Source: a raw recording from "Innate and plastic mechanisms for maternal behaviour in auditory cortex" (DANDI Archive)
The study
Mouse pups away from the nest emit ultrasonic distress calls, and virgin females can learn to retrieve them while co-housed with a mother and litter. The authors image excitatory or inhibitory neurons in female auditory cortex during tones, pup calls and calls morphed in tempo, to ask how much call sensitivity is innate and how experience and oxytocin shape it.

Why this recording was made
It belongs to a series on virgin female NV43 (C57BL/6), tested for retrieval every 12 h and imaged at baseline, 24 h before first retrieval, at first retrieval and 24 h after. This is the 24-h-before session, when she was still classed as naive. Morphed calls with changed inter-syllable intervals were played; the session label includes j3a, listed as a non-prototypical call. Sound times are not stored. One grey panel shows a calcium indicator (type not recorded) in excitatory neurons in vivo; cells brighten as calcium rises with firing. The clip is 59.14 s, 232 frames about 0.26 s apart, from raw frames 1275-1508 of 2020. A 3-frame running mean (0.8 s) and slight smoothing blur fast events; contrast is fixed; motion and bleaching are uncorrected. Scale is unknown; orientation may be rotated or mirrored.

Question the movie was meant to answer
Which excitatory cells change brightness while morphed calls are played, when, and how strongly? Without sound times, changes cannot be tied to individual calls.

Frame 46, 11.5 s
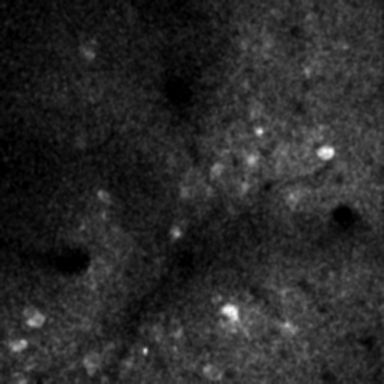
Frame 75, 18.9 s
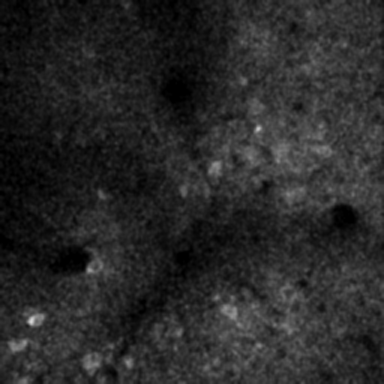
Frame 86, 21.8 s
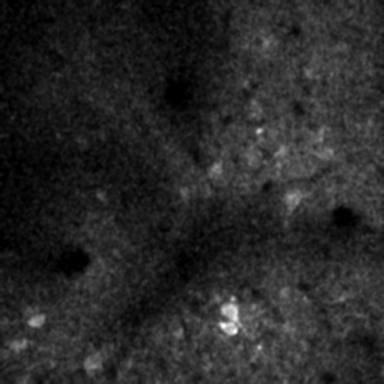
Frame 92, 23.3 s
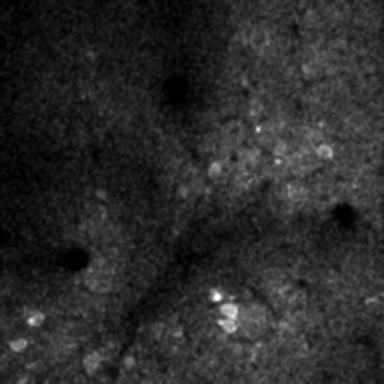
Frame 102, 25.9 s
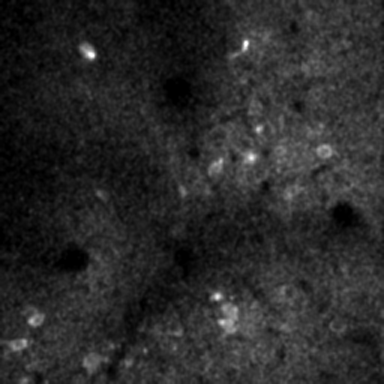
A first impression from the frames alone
The upper cell starts to brighten shortly before several of the tissue movements. Setting note times side by side shows an order the notes did not draw out. The cell is rising by 11.0 s (movement 11.5 s), 21.0-21.2 s (movement from 21.5 s), 39.4-39.9 s (movement near 41 s) and 57.1-57.3 s (movement near 58.4 s). So four of seven movements follow a rise begun in still tissue, and refocusing does not easily explain those onsets. It is not a strict rule: bursts near 9 and 30 s have no movement, movements near 34 and 55.6 s have no clear preceding burst, and near 46 s the order is confounded. Motor-related input to auditory cortex is established. Inference: the cell could carry pre-movement or arousal input, a sound could drive both cell and movement, or this is chance in a very active cell.

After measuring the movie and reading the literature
One cell's early brightening is probably chance
In the hearing cortex of a mouse, one very active nerve cell seemed to brighten just before four of seven jolts of the tissue, but only one of those leads is too long to be made by frame averaging, and the pattern is no more than chance among the many cells in view.

Does one excitatory cell in auditory cortex fire just before the tissue jolts? Securely, in 1 of 7 large jolts, which is not more than chance. The decisive tests (raw unaveraged frames, the whole recording, sound times, face video) could not be run.

The jolts are real: seven displacements of about 2 display pixels. Focus probably changes with them, because template match drops and the lower cell of the pair brightens within two frames of 6 of 7 (p 0.004), although at 22 and 58 s it may also be firing.

In the averaged frames the upper cell leads 4 of 7 jolts, as the first reader saw. But each shown frame averages three raw ones. I simulated a cell that brightens exactly when the tissue moves: after the same averaging and onset rule it appears to lead by a median of two frames, and by three or more in 24-42% of runs. The leads at 11, 21 and 57 s are one to three frames, so averaging alone could make them. At 57 s the tissue near the cell was also not still (0.44-0.51 px against a still level of 0.27), and at 21 s template match falls in the same frame. Only the 39.4 s burst, five to six frames before the jolt, stands clear. The cell doubles, its process lights up, and local displacement is small and not growing, though slightly above the still level. Requiring leads of four to eight frames leaves 1 of 7 against 1.06-1.78 expected.

Taken at face value, 4 of 7 against 1.24 expected is p about 0.015, and one definition at three to six frames gives 0.034. But the cell was noticed among about 40 active spots; allowing for that, p is 0.14-0.25 or 0.10-0.67 across settings. Using size of rise instead of onset gives p 0.29. Three of seven strict burst onsets precede no large jolt. Power is low: a synthetic 4 of 7 leader also fails, so a partial relation is not excluded.

Five other movies show no excess of leading cells, but have few jolts.

The nearest opened paper, PMC13326863, shows that brief twitches, spontaneous or sound-triggered, modulate subsets of excitatory auditory cortex cells. Only the lead of about a second would be new, and it rests here on one event. The dataset record mentions no movement analysis; the source paper could not be opened.

My judgement: coincidence plus averaging, about 70%; a common sound or arousal driver next. Cause is untested, and the claim extends to one cell in one movie.

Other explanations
1. Sound drives both the cell and a small movement or arousal, about 15%. For: calls were playing, and sound-evoked twitches are reported in mice (PMC13326863). Against or untested: no sound times; jolt intervals irregular (2.8-11.8 s); median background does not rise before jolts (-1.26, null sd 4.63, p 0.60). Under this rival the cell need not lead.

2. Pre-movement, arousal or corollary input to this cell, about 8%. For: the 39.4 s burst, 1 of 7. Against: 33.8 and 46 s have no rise; bursts at 8.5 and 29.7 s have no large jolt; leads vary.

3. Refocusing for the pattern as a whole, about 7%. For: the lower cell brightens within 2 frames of 6 of 7 jolts (1.81 expected, p 0.004; at 22 and 58 s it may also be firing); template match falls with the jolts; the upper cell brightens with the 55.6 s jolt (884 to 1077), so focus could brighten it too. Against: at 33.8 s it dims (845 to 754); the 39.4 s rise exceeds 800 units before the fast displacement and lights the cell's process.

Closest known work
Nearest opened: PMC13326863 (in part). Two-photon imaging of layer 2/3 excitatory auditory cortex neurons: brief whisking with whole-body twitches, spontaneous or tone-triggered, modulates a subset of neurons. Same: area, cell class, brief twitch-like movements, sound as a possible common driver. Differs: thousands of video-measured events with known sound times. I saw no passage on a single cell leading the twitch by about 1 s. What would be left as new is that lead, which here rests on 1 of 7 jolts in one cell.

PMC10499203 (in part): raised ongoing activity in many auditory cortex neurons during locomotion. Differs: sustained locomotion, not lead before jolts.

PMC9905016 (abstract only): sound-evoked activity in visual cortex predicted by small body movements. Differs: other area.

PMC4248668 (Schneider 2014): could not be opened; seen only as a citation.

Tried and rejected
Median background brightening before jolts: not above shifted controls. Strict onset rule: 3 of 7. Summed positive slope before jolts: p 0.29. Min-p correction: has a floor (a perfect leader still gave 0.168), replaced by max-z, which ranks a synthetic 7 of 7 leader at 0.017-0.06. My first report called the 58 s lead clear in still tissue; local registration and the averaging simulation withdraw that. The simulation's movement shape, decay and noise are assumed. First script failed on a software argument. Not possible here: raw unaveraged frames, the full 2020 frames, sound times, face video.

